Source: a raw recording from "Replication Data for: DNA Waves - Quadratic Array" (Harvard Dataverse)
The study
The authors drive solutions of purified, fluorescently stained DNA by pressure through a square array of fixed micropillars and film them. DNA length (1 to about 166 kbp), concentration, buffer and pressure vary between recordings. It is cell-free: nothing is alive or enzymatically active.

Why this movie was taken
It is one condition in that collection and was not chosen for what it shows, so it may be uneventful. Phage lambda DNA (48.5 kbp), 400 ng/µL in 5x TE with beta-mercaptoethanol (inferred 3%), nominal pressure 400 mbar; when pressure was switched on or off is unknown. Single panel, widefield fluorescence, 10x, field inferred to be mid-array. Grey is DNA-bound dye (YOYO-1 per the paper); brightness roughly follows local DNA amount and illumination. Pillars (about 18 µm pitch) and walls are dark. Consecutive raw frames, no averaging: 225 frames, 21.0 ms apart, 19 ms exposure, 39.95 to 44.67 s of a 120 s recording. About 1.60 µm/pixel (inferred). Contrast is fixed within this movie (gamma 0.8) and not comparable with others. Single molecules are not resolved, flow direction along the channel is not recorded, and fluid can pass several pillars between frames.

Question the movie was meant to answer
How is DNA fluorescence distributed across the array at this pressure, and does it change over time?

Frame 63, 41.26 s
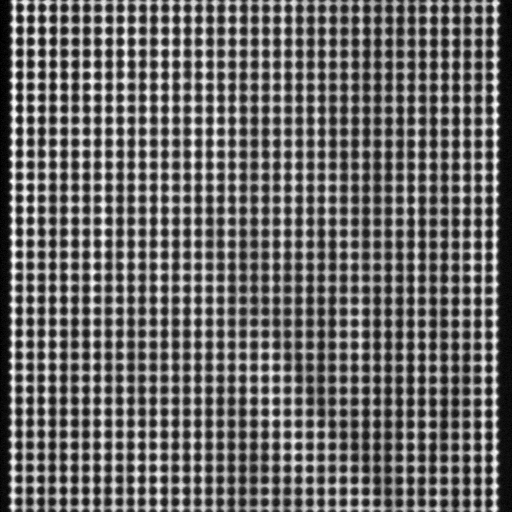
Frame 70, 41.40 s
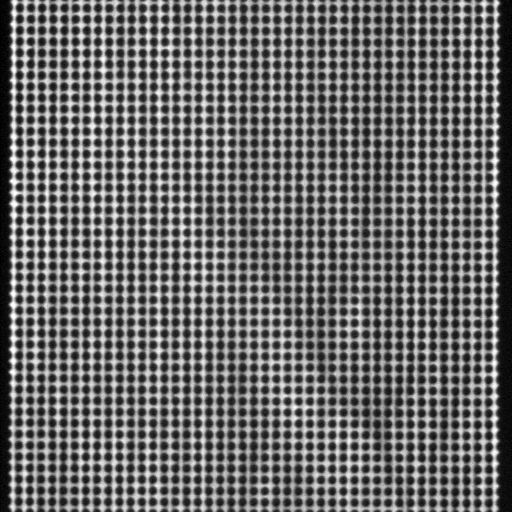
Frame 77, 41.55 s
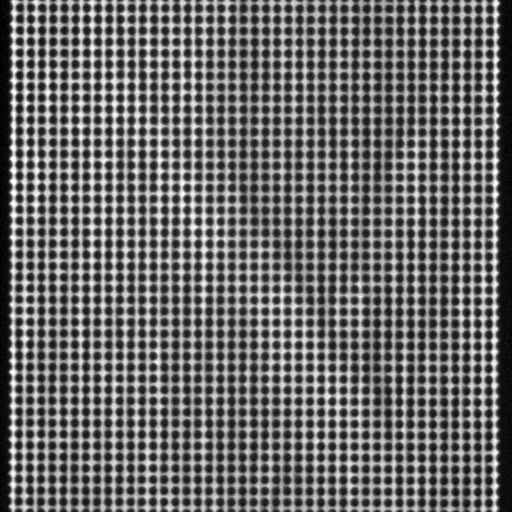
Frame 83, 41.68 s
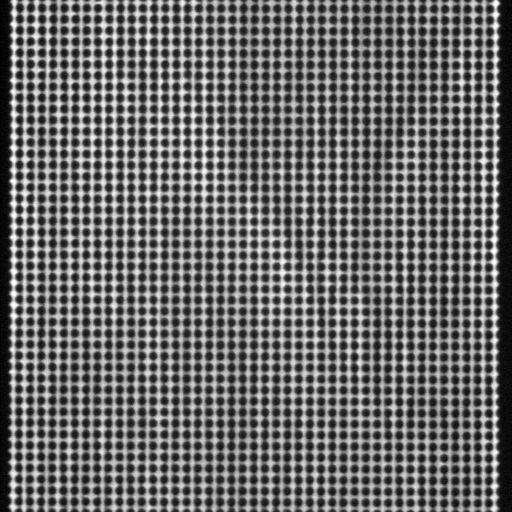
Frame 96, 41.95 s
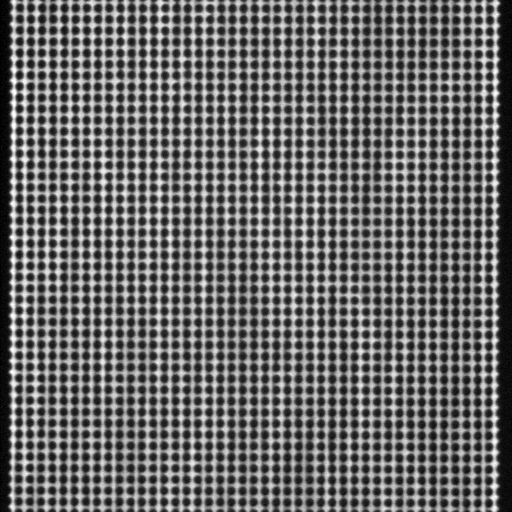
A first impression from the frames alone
Front contrast may lie largely in filling and emptying of the sheltered gaps between successive pillars. Seen: inside the depleted strips, successive pillars look joined into dark strings because the gaps between them are dim. In the rich flanks, the same gaps look filled and the pillars stand apart. The notes treat the front mainly as DNA moved between lanes. Known: DNA accumulates in such gaps and is shed from them in similar arrays [PMC10893274]. Inference: the front may be a travelling sequence of gap discharge (poor leading strip) and recharge (rich flank). This could produce a poor-rich pair slower than the fluid without net sideways transport. Blur and the gamma setting could exaggerate the impression.

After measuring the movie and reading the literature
Sheltered gaps overfill in the DNA-rich flank
As a DNA-rich wave crosses the pillar array, the sheltered gaps between pillars fill by proportionally more than the open lanes, but the lanes carry most of the total brightness change, and whether the dark strip ahead is lane loss or gap emptying depends on how the strip is picked out.

The first reader saw pillars joined into dark strings in the depleted strip of each front and standing apart in the rich flank, and proposed that the front is largely the emptying and refilling of the sheltered gaps between successive pillars. I followed lanes, throats beside pillars and sheltered gaps separately on gamma-inverted intensities.

The test that would decide the emptying half did not give one answer. If the strip is found from the lanes, gaps fall more than lanes in 0 of 17 and 1 of 22 columns; if it is found from the gaps, in 32 of 36 and 22 of 36. With a whole-cell selector the falls are equal in front 1 (-0.082 lane, -0.080 gap) and larger in gaps in front 2 (-0.072, -0.119), but a quiet interval shows the same kind of gap excess (-0.033, -0.079). Gaps therefore dip, without proof that the front adds to it. Gaps are darker than throats everywhere (ratio 0.73), so dark strings are the usual look.

The filling half holds. In the rich flank gaps gain more than lanes in 16 of 16 selector tests across two fronts, by about 0.14 to 0.35 against 0.07 to 0.14. These tests share data. By column it is clear in front 2 (22 of 22; 20 of 21) and mixed in front 1 (7 of 17; 9 of 16). At 2000 mbar the excess is present in 8 of 8; at 300 mbar, where I saw no fronts, it is absent with lane and throat selectors.

'Largely' fails. The gap box supplies about 20% of front contrast from 15.5% of brightness; the lane strip supplies 73%. That meets one of the reader's refutation criteria.

Could processing produce this? The images are 8-bit, contrast-clipped, depth-projected and blurred. Gap and throat have the same shape, and the dimmer gap has the larger absolute slope (1.71 against 1.50), reversed at 300 mbar (0.61 against 1.47), so offset, gamma or symmetric blur is unlikely to be the source. The 4.7 s excerpt holds two front windows, and it sets the time mean used for normalising. Light from out of focus and the 19 ms exposure limit timing: the gap leads by about one frame in correlation but peaks later in aligned front 1 traces, so order is unsettled.

Cause is untested. Lanes and gaps rise and fall with positive correlation at front scale, against a simple local swap as the main cause; sideways transport was not shown. The nearest opened paper, PMC10893274, already describes depleted gaps with accumulation and shedding in the same array type, and PMC10603618 abrupt accumulation in vortices with waves. The source paper could not be opened. What remains is a modest budget of a known process.

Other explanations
1. First reader: poor strip is gap discharge, rich flank is recharge, gaps carry most of the contrast. For: recharge is seen; gap and cell selectors show gap dips; at 2000 mbar gaps empty more than lanes in 8 of 8 tests. Against: lane strip carries 73%; at 400 mbar the gap dip in the strip is not clearly beyond the quiet window; no antiphase exchange at front scale (N-G signal correlation +0.26 and +0.73). As full account 0.1; gap emptying as a contributor remains open at 400 mbar and is supported at 2000 mbar.
2. Pure concentration wave with equal fractional change. Against: rich-side gap excess 16 of 16. For: poor side of front 1 is equal with the cell selector (-0.082, -0.080). Probability 0.07.
3. Blur, gamma, black offset. Against: absolute slope G 1.71 versus T 1.50 at equivalent geometry, reversed at 300 mbar (0.61 versus 1.47). Probability 0.04.
4. DNA stretching or orientation changing brightness. Not testable in one channel. Probability 0.09 as main cause.

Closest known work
Nearest: PMC10893274 (opened). Same: quadratic array, lambda DNA, low-DNA regions in gaps between pillars along the flow, periodic accumulation and shedding of DNA in gap vortices (text refers to Fig. 8G and Movie S2, not seen). Differs: no gap/lane budget across a front in the passages read.
PMC10603618 (opened). Same: depleted dead zones; vortices mix and vanish just before a wave; 'fairly abrupt accumulation of DNA in the vortices' with waves; unit-cell intensity over time (Fig. 4). Differs: triangular pillars; no separate gap and lane amounts in the passages read.
PMC9611613 (opened): wave peaks in DLD; no gap analysis in the passages read.
Left as new: only the numbers, about 20% of contrast in the gap box and a rich-flank excess over lanes.

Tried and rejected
Claim that the poor strip is a lane dip without gap emptying: rested on lane and throat triggers; gap and cell selectors reverse or equalise it, and quiet lane streaks (N -0.027 to -0.064, G -0.009 to -0.020) and 300 mbar (N 0.001 to -0.043, G -0.012 to -0.003) show the same lane-only dip, so it is not front-specific. Withdrawn.
Gap-triggered column counts: 36 of 36 also in quiet, selection effect.
Gap-to-lane exchange in residuals: near zero in the same cell at 400 mbar, -0.13 two rows away; inconclusive.
Front versus fluid speed and sideways transport: not measurable or undecided.

